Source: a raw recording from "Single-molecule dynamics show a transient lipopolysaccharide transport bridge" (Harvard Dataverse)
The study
The authors film single dye-labelled subunits (LptA, B, C, D or E) of the lipopolysaccharide (LPS) transport machine in bacteria, inferred to be live Escherichia coli. By general knowledge, these proteins carry LPS from the inner to the outer membrane. Some recordings change LptC, fuse LptC to LptA, or inhibit LpxC, each with controls.

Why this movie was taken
It is one of several recordings of labelled LptA (yellow to white; tag and dye unknown) in cells with arabinose-inducible extra wild-type LptC, here induced (concentration unknown); uninduced controls exist. TIRF lights only the cell side next to the coverslip. Blue is one inverted phase-contrast still taken about 30 s earlier and repeated in every frame, so it cannot show change and may be offset. 150 frames, 0.10 s apart, cover 0 to 15.2 s of a 51 s recording; no stimulus during it. The view is a spot-rich 30.7 µm crop, 0.080 µm per pixel, smoothed, background-subtracted, with fixed contrast; the brightest objects saturate. No bleach or drift correction. Spots can vanish by bleaching, blinking or leaving the lit zone; some may be dye on glass. Brightness and spot counts are not comparable between movies.

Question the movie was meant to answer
How do labelled LptA molecules move or stay in place when extra wild-type LptC is induced?

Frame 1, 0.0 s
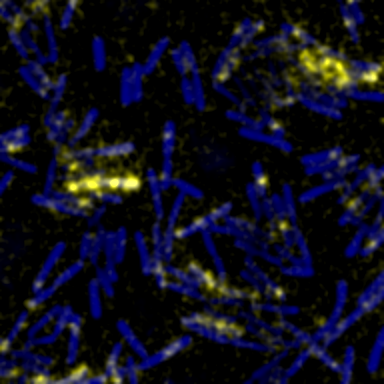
These rod-shaped cells, probably live *E. coli*, must move LPS from the inner membrane, where its synthesis is completed, across the aqueous periplasm to the outer membrane. From other work, LptB2FG uses ATP to extract LPS and pass it to membrane-anchored LptC. Periplasmic LptA then links LptC to LptD/E, which inserts LPS into the outer surface. LptA's mobility should therefore reflect its partners: free LptA would probably move too fast to form sharp spots in 0.1 s, LptA held only by LptC could drift with the inner membrane, and LptA within a complete bridge should be nearly fixed by slow-moving LptD. Induced extra LptC could offer LptA more docking sites, or draw it away from complete bridges.

At the start, labelled LptA is very uneven between cells. Many rods carry little signal or a few faint spots, while one elongated rod, or cells end to end, holds about four saturated foci along its length, and another crowded group is also bright. This could reflect unequal LptA levels, dye uptake, damaged cells or adsorbed dye. The foci may contain many molecules, so dimmer, isolated spots are better candidates for single LptA. One frame cannot show which are anchored; persistence in place will be the test.

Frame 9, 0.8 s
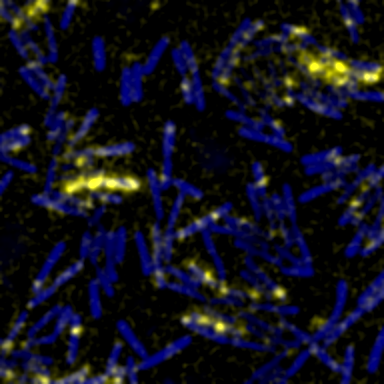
Labelled LptA seems to be in at least two states: some is held in place within the envelope and some is mobile. In the brightest rod, the two inner foci blur and dim around 0.2-0.3 s but keep within about 0.2 µm of their starting places in every frame to 0.8 s, so they are not chance crowding that re-forms anywhere along the cell. The outer LptA is looser: the left-end focus disperses by about 0.4 s and another builds near that end by 0.8 s, while the right-end focus smears and sharpens again. The rod's total signal falls by about a fifth at 0.3 s and then recovers, which bleaching alone would not do; blinking and movement in and out of the lit zone could. Foci this bright probably hold several LptA molecules, some perhaps in bridges and others drifting with inner-membrane LptC, though this is a guess.

An isolated LptA spot near a cell end in the lower right group also keeps its place throughout. It could be LptA held in a bridge to LptD, but 0.8 s is short, and dye stuck to glass would look the same.

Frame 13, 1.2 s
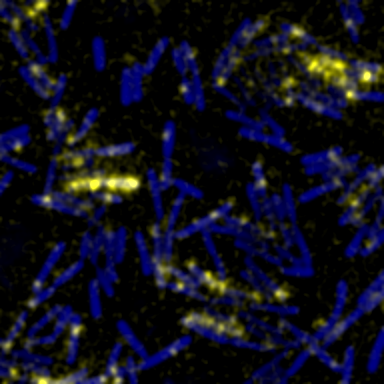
LptA continues to show both spreading and retention, and the contrast is clearest between two bright cells. In the bright rod of the lower central group, two LptA foci at 0.8 s lose definition by about 1.1 s and become a patchier, more even band along the cell. Because signal fills in around the old foci, redistribution explains this better than bleaching alone. Mobile LptA, perhaps carried by inner-membrane LptC or briefly free in the periplasm, could produce it, but overlapping molecules prevent tracing individual paths.

In the brightest rod, by contrast, the two inner foci stay put for all 0.4 s, as they have since the start, while the signal at both ends fluctuates. Some LptA there is probably held, or continually replaced at the same sites. The isolated cell-end spot in the lower right group also persists, now for 1.2 s, dipping at 1.0 s. This fits LptA anchored in a bridge, though stuck dye remains possible.

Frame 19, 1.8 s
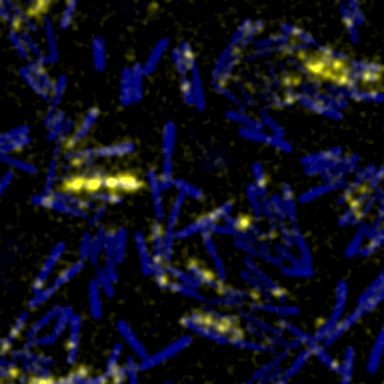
LptA is both held and redistributed within the same crowded envelope. In the brightest rod, the left-of-centre focus and the one beside it keep nearly the same positions for 0.6 s. The right end thins around 1.4 s and refills, while a separate focus builds toward the left end by 1.7-1.8 s. This supports a retained LptA fraction among mobile molecules, although continual replacement at a preferred site would look the same. The regained signal argues against bleaching alone, but not against blinking.

In the central-right group, a faint LptA spot brightens unevenly from 1.3 s, becoming strong and compact by 1.8 s without travelling visibly. LptA may be accumulating or slowing there, perhaps at LptC or a bridge; dye recovery or movement deeper into the lit zone could also explain it. The cell-end spot in the lower right group remains detectable but dimmer, extending its dwell to about 1.8 s. None of this identifies the binding partner.

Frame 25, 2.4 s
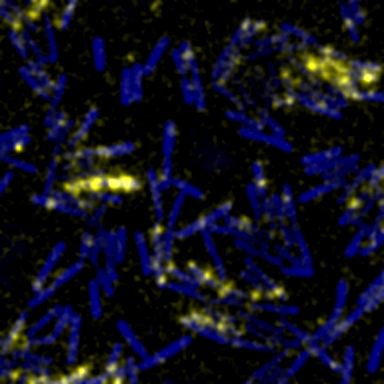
LptA retention at some sites is brief. The compact LptA focus in the central-right group, which had built up by 1.8 s, holds its place until 2.0 s, then drops sharply by 2.1 s and leaves only a weak, spread signal. This weakens my earlier idea of LptA accumulating at a lasting site. Transient docking on LptC or a bridge, a chance encounter of mobile molecules, or dye blinking and bleaching could each explain it, since no molecule is seen leaving.

Elsewhere LptA stays longer. A spot where cells meet below the centre keeps its position throughout these 0.6 s, while neighbouring signal rearranges, and a spot in the left-edge group, faint at 1.9 s, sharpens in place by 2.3-2.4 s. In the brightest rod the left-of-centre focus survives, but the focus on its left fades. Such a range of dwell times suits LptA exchanging between mobile and held states, though these spots may contain several molecules, and stuck dye could imitate the longest stays.

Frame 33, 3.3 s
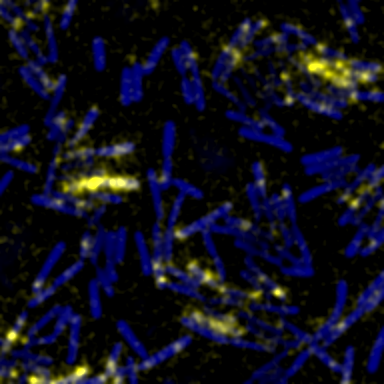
LptA signal can return to the same place after fading, so some losses I read as possible departures may not be. In the crowded upper-right group, the rightmost LptA focus is strong until 2.6 s, weakens to a diffuse patch by 2.9 s, then is compact again in nearly the same position by 3.2 s and dims once more. A held LptA blinking, or repeated capture of passing LptA at one docking site, would both do this; bleaching of a single dye would not. The group's left focus persists while the signal beside it rearranges.

Other retained LptA differs in timing. The left-edge spot stays in place but fades by 3.2-3.3 s, roughly a second after it sharpened, while the spot where cells meet below the centre has now lasted about 1.5 s. In the lower-left group, spread LptA signal gives way to a compact focus by about 2.9 s, which remains to 3.3 s, perhaps through capture. Bridges to LptD could hold the longest-lived spots, but stuck dye remains possible.

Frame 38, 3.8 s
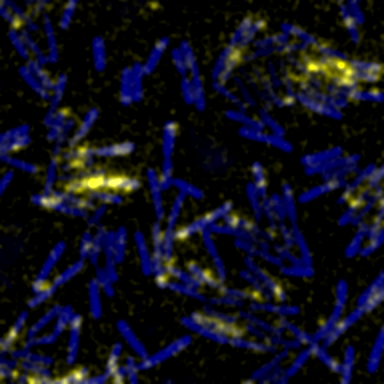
LptA is concentrated at a new site, while some other stays come to visible ends. At the lower end of the diagonal rod below centre, weak LptA signal builds at 3.3-3.4 s into one of the strongest isolated spots in the field by 3.5 s, and is still there at 3.8 s. Capture of mobile LptA by LptC or a bridge could explain this, as could dye recovery or entry into the lit zone.

In the crowded upper-right group, a small LptA spot left of the bright mass keeps its place from 3.3 to 3.7 s and is gone at 3.8 s. Such an abrupt loss, with no rise nearby, fits bleaching or blinking at least as well as release. The compact lower-left focus weakens and ends as a streak along its cell, so any capture there was brief. LptA signal also returns to the pole of a nearly dark central cell at 3.7-3.8 s, a place where it has already come and gone several times, which suits repeated visits or one blinking dye better than a first arrival. It also rises in cells flanking the brightest rod.

Meanwhile, the brightest rod's left-of-centre focus persists, and the spot where cells meet below the centre reaches about 2 s. Bridge-bound LptA would behave this way, but replacement or stuck dye remains possible.

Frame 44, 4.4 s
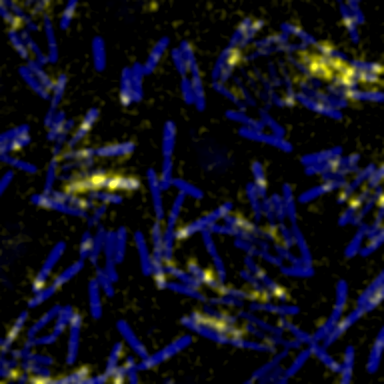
LptA is again being concentrated at single sites in cells that hold spread signal. In the small tilted rod above the brightest one, LptA haze lies along the cell until about 4.0 s, then a compact spot stands out at 4.1 s and stays nearly fixed to 4.4 s. Capture of mobile LptA, perhaps by LptC or a bridge, would do this; slowing or dye recovery could too. At the lower end of a nearly dark cell cluster left of the upper centre, another LptA spot appears by about 4.2 s and is still there. The spot at the lower end of the diagonal rod also holds its place, strongest at 4.3 s.

Other arrivals do not last. The LptA signal at the dark central cell's pole fades by 4.1-4.2 s without a visible exit path, one more in a series of short appearances there rather than stable docking, or a dye that switches on and off.

The brightest rod keeps two main foci, slightly changed in shape, and the spot where cells meet below the centre dims but reaches about 2.6 s. Bridge-held LptA, local replacement and stuck dye remain possible.

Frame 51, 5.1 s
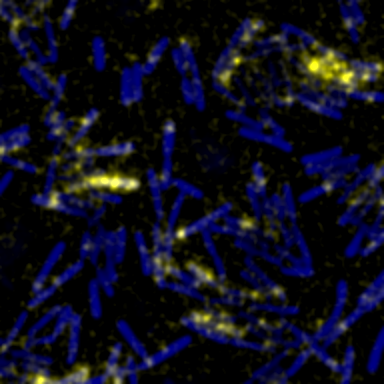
LptA held at neighbouring sites is lost independently. In the brightest rod, the left-of-centre focus, in place since the start, weakens after about 4.4 s and is only a streak leading toward its neighbour by 5.0-5.1 s, whereas the focus right of centre stays compact in the same place. Release of several LptA molecules into a local mobile pool would leave such a streak; bleaching of some of them may contribute. The spot where cells meet below the centre also loses its compact form.

In the cell flanking the upper-right group, LptA is at two sites at once. A focus near the middle keeps its place from 4.4 to 5.1 s, fluctuating in brightness, and a second focus appears nearer the lower end from about 4.7 s and is strongest at 5.0 s, some 1.8 µm away. Because the first remains, the second must be a different molecule or group, newly captured, recovered from a dark state or moved into the lit zone, rather than the same LptA having shifted along the cell.

The dark cluster's LptA spot fades within about 0.3 s, so its docking was brief, or the dye switched off. In the crowded upper-right mass, the left focus persists throughout, as expected of bridge-held or locally replaced LptA.

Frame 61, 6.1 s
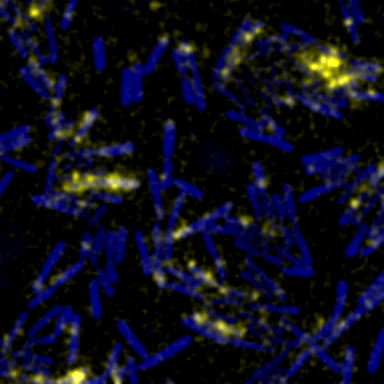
Long-held LptA continues to turn over. In the crowded upper-right mass, the left focus I had listed as persistent loses its identity after about 5.6 s, and by 6.1 s the strongest signal lies elsewhere in the group. Lasting anchorage of that focus in one bridge now looks less likely than exchange among many LptA molecules. In the brightest rod, one focus right of centre stays in place until 5.9 s, then weakens at 6.1 s while signal remains along the cell's left half; release or dye loss from a multi-molecule cluster could do this.

Shorter stays surround it. LptA stands out at the left end of the rod just above from 5.3 to 5.6 s and is gone by 5.8 s. At the central cell's end, a compact LptA spot becomes a streak along the cell, as if LptA had left a docking site but remained in the envelope, perhaps on LptC. In the lower-left group, one focus fades as another builds about 3 µm away; separate molecules, possibly in different cells, could explain that.

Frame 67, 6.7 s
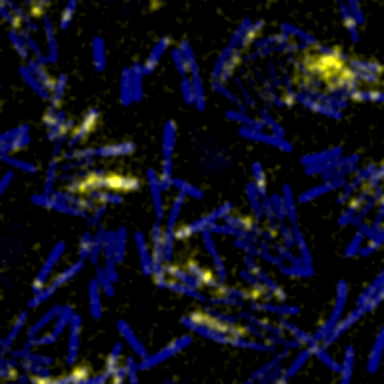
LptA is concentrating again at a site it seemed to be leaving. In the brightest rod, the right-of-centre focus sharpens at 6.2-6.3 s, strengthens by 6.4-6.5 s and then holds its place to 6.7 s, while signal toward the left end thins. The weakening I noted at 6.1 s was therefore temporary, and lasting dye loss alone cannot explain it. Recruitment from the cell's mobile pool, perhaps by LptC or partial bridges, would do this; chance crowding, blinking or entry into the lit zone also could. Saturation hides how much LptA gathers there.

Capture looks looser elsewhere. In the small tilted rod above, LptA signal brightens at 6.3-6.4 s and stays elongated along the cell, with two peaks in some frames, so it probably contains more than one molecule. In the diagonal rod below centre, the streak near the lower end resolves into two adjacent LptA spots about 0.7 µm apart by 6.7 s. In the lower central rod, an end focus at 6.6 s relaxes into a band by 6.7 s, too briefly to suggest a stable bridge.

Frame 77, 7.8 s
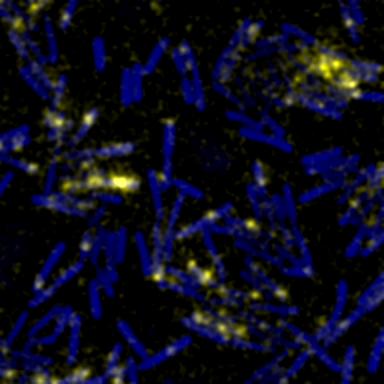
LptA fades at one site and stands out at another within the same cell, while a subset stays docked. In the diagonal rod below centre, the paired LptA spots at the lower end persist until about 7.4 s before weakening. A separate spot nearer the other end is already present by about 7.1 s, some 2 µm away, and is the clearest one by 7.8 s. The two coexist for about 0.3 s, so this is not one LptA released and recaptured; different molecules occupy the two sites, by new docking or dye recovery.

Steadier LptA lies at the lower edge of the crowded upper-right group and in the small rod right of centre. Both spots have kept their places since the first frame, now 7.8 s, while fluctuating in brightness, as bridge-held LptA might, but so would local exchange or stuck dye. Within the crowded mass, LptA's broad bright patch breaks into smaller, dimmer foci, through dispersal or dye loss.

LptA at the edge of a dark neighbouring cluster peaks at 6.9 s and is gone by about 7.3 s. The brightest rod's right-of-centre focus survives while creeping about 0.3 µm toward the cell end, which suits a changing or slowly drifting population better than one fixed bridge.

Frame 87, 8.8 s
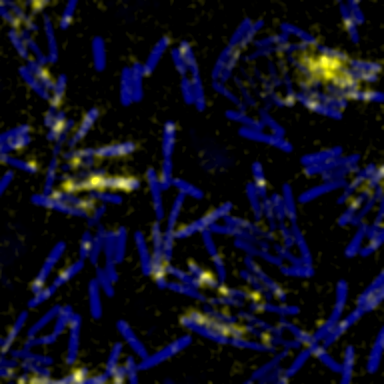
LptA is now lost from one site in the brightest rod while it is held at others. From about 8.1 s the focus near its middle tightens and stays put to 8.8 s, and another stands near the left end, but the right-of-centre focus, still intense at 8.6 s, has loosened into a band reaching the cell end by 8.8 s. Release into a local mobile pool fits better than bleaching alone, because signal remains alongside.

In the diagonal rod, the LptA spot nearer the upper end stays within about 0.3 µm of its place from 7.8 to 8.7 s, and a second, fainter spot flickers on near the lower end, most clearly at 8.5 s. Both are present together, so they are separate molecules rather than one LptA crossing 2-3 µm; by 8.8 s both are diffuse.

The LptA spot in the small rod right of centre has now been labelled at the same site for all 8.8 s, consistent with bridge anchorage, local replacement or stuck dye, whereas the compact focus in the central-right group fades by 8.3 s.

In the upright rod above centre, an LptA spot near the upper pole begins to move down the cell after about 7.9 s, and has covered roughly 0.5 µm by 8.8 s.

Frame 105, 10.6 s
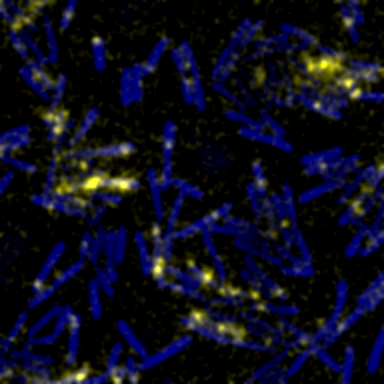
One LptA now travels steadily along its cell. In the upright rod above centre, a single spot moves down from the upper pole by about 1.3 µm over 1.8 s, roughly 0.6 µm/s, usually 0.4 µm or less per 0.3 s. The distance is within reach of an inner-membrane protein: in other work, TatA and a simple one-helix protein diffuse at about 0.13 and 0.4 µm²/s (PMC4276291). LptA riding on LptC is therefore possible. However, the spot keeps going the same way with little scatter, which random membrane diffusion seldom does, and I know of no motor that would drive LptA so fast. An anchored bridge or free periplasmic LptA fits poorly; replacement by other molecules cannot be excluded.

Other LptA is held. In the rod just above the brightest one, a spot near the right end stays from 9.1 to 10.6 s, while the left-edge spot lasts until about 9.8 s and disappears by 10.0 s. Two long-held spots end abruptly: the one at the lower edge of the upper-right group, in place since the start, weakens sharply at 10.4 s, and one in the dark cluster below the brightest rod, present for about 8 s, is lost at 10.5 s. A step loss suits bleaching of one dye or complete release.

The brightest rod's LptA spreads into a row of foci, then a band by 9.7 s, before concentrating again at its middle and right. A strong LptA focus also builds near where cells meet below centre at 9.8-10.1 s, about 1 µm from the earlier spot, so it is not a return to the same site.

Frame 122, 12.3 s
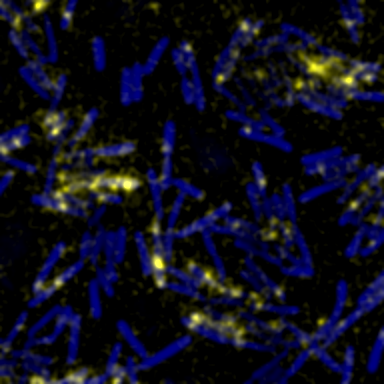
Labelled LptA stays for over a second at some sites, and neighbouring sites let go at different times. In the brightest rod, the middle focus keeps its place until about 12.0 s, then dissolves into a patchy band by 12.3 s, whereas the right focus broadens at 11.7 s and is compact again by 12.0 s. Bleaching alone would not restore it, so exchange at a favoured site or crowding of many LptA molecules fits better than one fixed bridge.

In the rod above, the right-end LptA spot, seen since about 9.0 s, relaxes into a dim band by 11.8 s, after roughly 2.7 s. Where cells meet below centre, LptA persists throughout; bridge anchorage, replacement or stuck dye could explain that.

The LptA travelling down the upright rod continues in the same direction until about 11.3 s and then fades, having covered about 2 µm in all at a nearly constant 0.6 µm/s.

LptA also arrives elsewhere: a left-edge focus stands out at 11.4 s, then weakens, and LptA appears at both ends of the cell flanking the upper-right group, first the upper, then the lower by 12.3 s. Capture by LptC or bridges is possible, but so is dye recovery.

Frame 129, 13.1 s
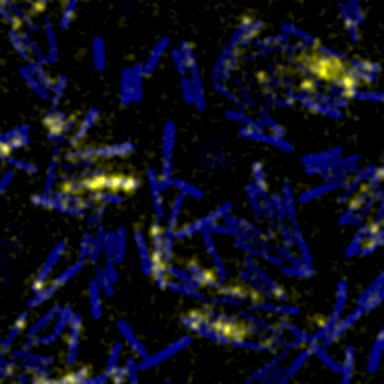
LptA held for seconds where cells meet below centre now lets go. Its focus stays compact until 12.6 s, but by 12.9 s the signal has loosened into a patchy streak along the cell, with weaker foci at 13.1 s. Because LptA signal extends along the envelope as the focus weakens, the stuck dye I kept open looks less likely as the main source. Release of several LptA molecules from LptC or bridges, or dispersal of a chance crowd, fits better, although some bleaching may contribute.

In the brightest rod, LptA fills in between the middle and right foci, making a nearly continuous row by 12.9-13.1 s, consistent with repeated short captures at many sites.

In the lower-left pair, LptA fades from one rod while a compact spot strengthens at the neighbour's lower end and lasts to 13.1 s. LptA should not cross between separate cells, so these are probably independent molecules. Other stays are short: the central-right foci weaken by 12.4 s, and the lower spot in the cell flanking the upper-right group is lost by about 12.9 s.

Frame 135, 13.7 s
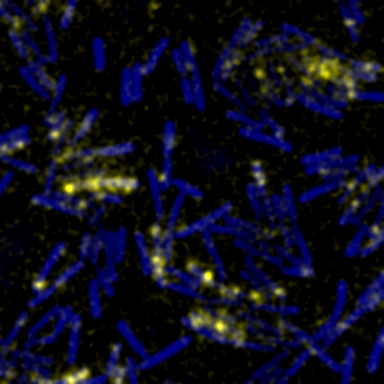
LptA is gathered at one end of the brightest rod while its strongest sites at the other end loosen. The middle-to-right row of foci stays intense until about 13.3 s, then weakens unevenly to a smoother band by 13.7 s. Near the left end, a faint LptA patch becomes a compact focus within about 0.1 s at 13.5 s and holds its place to 13.7 s. These ends lie over 4 µm apart and may belong to separate end-to-end cells, so direct transfer is unlikely. Capture of nearby mobile LptA by LptC or partial bridges is more plausible, though dye recovery or chance crowding could look the same.

In the lower central rod, LptA relaxes into a band by 13.3-13.4 s, then re-forms a focus by 13.5 s, again fitting short captures better than bleaching alone. The compact spot in the lower-left pair, by contrast, stays fixed throughout, as bridge-held LptA would, although stuck dye or local replacement remains possible.

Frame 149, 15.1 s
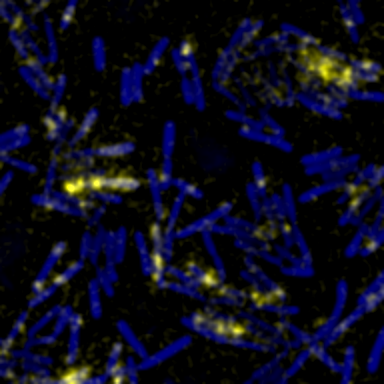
LptA is still being held and released at the end of this stretch, with neighbouring sites letting go independently. In the brightest rod, the left-end focus that formed at 13.5 s keeps its place to 15.1 s, as does the middle focus, while distinct foci at the right end smooth into a band after 14.6 s. Where cells meet below centre, LptA forms a streak at about 14.3 s, tightens by 14.5 s into two foci about 2.2 µm apart that last to about 15.0 s, and loosens again by 15.1 s. Repeated short captures, or crowding of mobile molecules, fit this better than lasting bridges.

The compact LptA spot in the lower-left pair drops by almost half within about 0.1 s at 14.7 s but does not vanish, returning to roughly the level it had for most of the recording. One or more LptA molecules have probably bleached or left, while another stays at the same site. Faint signal then appears at that rod's other end, but later and more weakly, so separate molecules are as likely as release and recapture. The part that remains could be LptA in a bridge, locally replaced LptA or stuck dye.

LptA thus shows mixed mobility with extra LptC induced, but only the uninduced controls can show whether LptC causes it.

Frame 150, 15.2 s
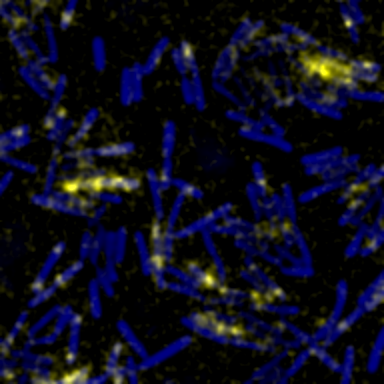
LptA's arrangement barely changes in this last 0.1 s, so no new docking or release can be claimed. In the brightest rod, LptA remains concentrated at the left end and middle, now held at the left end for about 1.7 s, while signal to the right flickers. The spot in the small rod right of centre also stays in place, as LptA in a bridge would, although local replacement or stuck dye remains possible.

In the crowded upper-right mass, the right-hand LptA focus softens while the left one stays strong and signal still covers the group. One frame cannot separate release from blinking. In 0.1 s, a typical inner-membrane protein would cover only about 0.2 µm, whereas free periplasmic LptA could travel about a micrometre. Fast loosening could therefore reflect LptA briefly leaving its partners, but these overlapping molecules cannot show it.

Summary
LPS must cross the periplasm from inner-membrane LptB2FG and LptC, through LptA, to outer-membrane LptD/E (known from other work). LptA's mobility should therefore reflect its partners: nearly fixed in a complete bridge, drifting on LptC alone, fast when free. Over 15.2 s, LptA showed retention, redistribution and, once, steady travel. In the brightest rod, which probably spans more than one cell, the left-of-centre focus stayed in place from the start to about 4.4 s, then faded into a streak. The right-of-centre focus lasted to about 8.6 s with a brief dip near 6.1 s, creeping about half a micrometre toward the cell end from 6 s. Middle and right foci (about 10 to 12 s) and a left-end focus (from 13.5 s) followed. Where cells meet below the centre, one focus gave way to a stronger one about 1 µm away by 10 s, which loosened and re-formed. Along the flanking and diagonal rods, foci at two places coexisted, so they were different molecules. Several isolated spots kept their places for the whole 15.2 s, and one held from the start weakened sharply at 10.4 s. Binding to LptC or bridges among mobile molecules could explain this, as could crowding, blinking and, for losses, bleaching. The cells' overall LptA pattern otherwise stayed much the same.

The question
Partly answered. With extra LptC induced, labelled LptA shows mixed behaviour. Some spots stay from tenths of a second to the full 15.2 s: those in the small rod right of centre, at the lower-right cell end and in the lower-left pair could be followed throughout, wandering no more than the measurement scatter of about 0.05-0.08 µm, though replacement is possible. Other LptA spreads, or appears and fades at new sites. The movie does not give bound fractions, true dwell times or binding partners, because molecules overlap and dyes blink. It cannot show whether LptC alters LptA. Two uninduced recordings also contain spots fixed for 15.2 s, so such long stays do not require induction; how often they occur needs tracks from matched controls.

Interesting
1. LptA labelling differs greatly between cells, and several rods stay nearly dark or show LptA only briefly. Expression, dye entry or damaged envelopes could differ. The difference is clear, its cause unknown. Test with a viability dye, a second LptA tag and an untagged control.

2. Some LptA stays fixed for all 15.2 s. Bridges anchored by LptD could do this: in other work an outer-membrane protein, FepA, was confined to a patch about 0.18 µm in radius (PMC5147803). However, a faint spot just outside the cell outlines near the crossing rods is equally fixed and also lasts throughout, and an induced replicate has fixed spots off the cells, so persistence alone does not prove anchoring. High confidence in the immobility, low in its cause. Test by co-imaging LptD and by imaging unlabelled cells on dye-treated glass.

3. The upright rod's LptA travelled about 2 µm in one direction from about 7.7 to 11.3 s, at a nearly constant 0.6 µm/s and with no more scatter than held spots. An inner-membrane protein carrying LptA could cover that distance by diffusion, but rarely so straight, and no known Lpt step would drive it. It is one spot chosen because it stood out. Moderate confidence in the steady motion, low in any cause. Test with sparse labelling, many tracks, two-colour LptA-LptC imaging and an LptC-binding-deficient LptA.

